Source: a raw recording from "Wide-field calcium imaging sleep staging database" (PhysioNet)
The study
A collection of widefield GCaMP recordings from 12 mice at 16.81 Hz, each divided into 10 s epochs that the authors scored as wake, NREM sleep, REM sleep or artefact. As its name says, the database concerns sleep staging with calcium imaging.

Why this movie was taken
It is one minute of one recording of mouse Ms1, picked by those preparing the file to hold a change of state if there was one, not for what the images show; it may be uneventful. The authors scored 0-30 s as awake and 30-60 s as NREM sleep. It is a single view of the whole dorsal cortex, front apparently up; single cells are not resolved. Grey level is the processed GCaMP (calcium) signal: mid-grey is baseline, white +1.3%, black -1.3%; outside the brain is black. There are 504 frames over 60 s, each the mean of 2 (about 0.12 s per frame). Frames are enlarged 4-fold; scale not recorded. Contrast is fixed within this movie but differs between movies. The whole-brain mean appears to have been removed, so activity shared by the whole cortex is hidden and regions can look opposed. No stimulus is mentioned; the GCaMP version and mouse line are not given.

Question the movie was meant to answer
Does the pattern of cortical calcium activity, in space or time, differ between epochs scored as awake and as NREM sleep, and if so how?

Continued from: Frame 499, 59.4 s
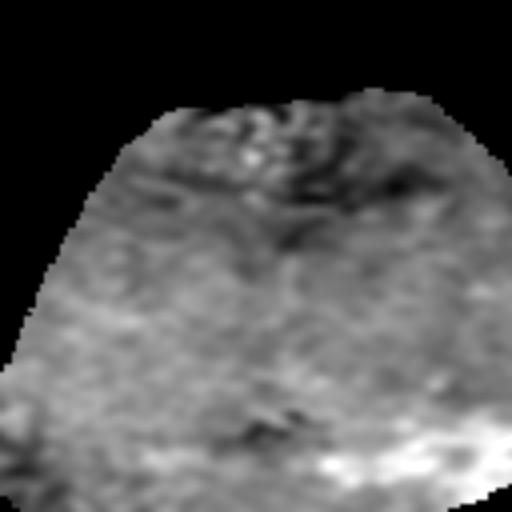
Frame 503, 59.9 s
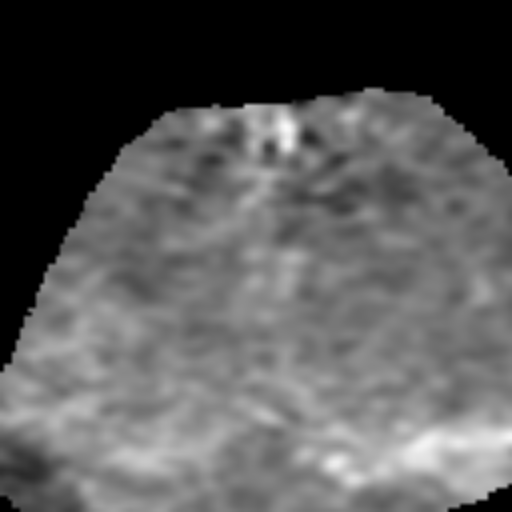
The mouse's movement is probably ending, and its cortex returns to weak, patchy activity with no rebound or slow wave following. The frontal low has recovered in steps since 58.9 s, from about 1.1% below the mean to about 0.7% at 59.4 s and 0.4% at 59.5 s, then fades in place to faint patches by 59.9 s, with the medial motor low weakening alongside it. Neurons resuming firing could raise GCaMP this fast, so speed alone does not separate that from tissue moving back; the fixed position and borders of the low favour the brain's return.

The rear recovers more slowly. The presumed sinus remnant lasts to 59.6 s and has nearly gone by 59.9 s, but the rear margin, though dimmer, stays high on one side and the opposite corner stays low, so a residual tilt or rotation is likely. Somatosensory cortex keeps only a faint posterolateral rise on the corner's side, which that tilt could also explain.

Over the minute, similar movement-like disturbances occur in both scored states, and so do soft medial frontal/motor rises, near 1, 8.5, 22 and 28 s in scored wake and near 39.7, 52 and 56.6 s in scored NREM. The rises are therefore no mark of NREM here, and mean removal would hide slow waves shared by the whole cortex.

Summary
Cortical neurons admit calcium as they fire, and GCaMP pools this over local populations. In other work, waking neuromodulators keep these populations firing out of step, while their withdrawal in NREM lets networks alternate between active and silent periods.

Here the cortex mostly shows weak, patchy activity with soft regional swings lasting about a second. During scored wake, abrupt disturbances from about 13.7 to 18.1 s lower motor/frontal cortex, change the rear margin and mark a presumed venous sinus; the mouse probably moved. Probable somatosensory cortex rises during them, about three times more in one hemisphere at 16.3-16.5 s, then drifts below the brain mean by 24 s and slowly recovers through scored NREM, with no switch at 30 s. Smaller frontal dips of the same kind appear at 26.2, 38.4 and 40.6 s. During scored NREM, clearer disturbances come at 52.6-53.4 and 54.4-55.2 s, and the largest begins at 58.1-58.2 s and largely fades by 59.9 s, leaving a probable residual tilt. Medial frontal/motor cortex rises softly in both states. No travelling slow wave was seen.

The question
In this minute the visible pattern does not differ clearly between scored wake and scored NREM. Away from the largest disturbances, regional fluctuation at about 0.5-4 Hz in middle cortex is equal within a few per cent before and after 30 s. The same comparison does find NREM higher in two other recordings with the mean removed, by about a fifth in another minute of this mouse and a quarter in mouse Ms8, so it can detect a difference. Soft medial frontal/motor rises, which looked like a candidate at 39.7 and 56.6 s, also occur near 1, 8.5, 22 and 28 s in scored wake, at least as often. The strongest patterns, at 14-18 s and 54-59.4 s, occur in both states and probably reflect movement. Light or interrupted NREM is one explanation for the lack of contrast. Mean removal would also hide slow waves shared by the whole cortex, so their absence here is not evidence against them, and one minute of one mouse cannot settle the general question.

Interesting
1. Three movement-like disturbances, at 52.6, 54.4 and 58.2 s, fall within the last 10 s scored as NREM. They could be brief arousals that a 10 s score absorbs. In mouse motor cortex, micro-arousals under 5 s bring reduced firing (PMC13183868), so part of the frontal low could be real. I am moderately confident of movement, less of arousal. Test with EMG, pupil video and finer EEG scoring.

2. At 58.1 s somatosensory/motor cortex rises about 0.1 s before the frontal low. It could be firing that accompanies or precedes movement. Confidence is low to moderate: body movements shift the brain, and activity-independent GFP can change by about 1% at locomotion onset (PMC12119086). Compare with GFP control mice, register the brain's position, and check the order over many movements.

3. Posterior cortex of both hemispheres rises equally, by about 0.2%, at 23.9-24.8 s. Shared retrosplenial and visual firing could do this; blood volume, which fluctuates with arousal (PMC7758068), is an alternative. Confidence is low. Analyse with the mean retained, alongside haemoglobin signals.

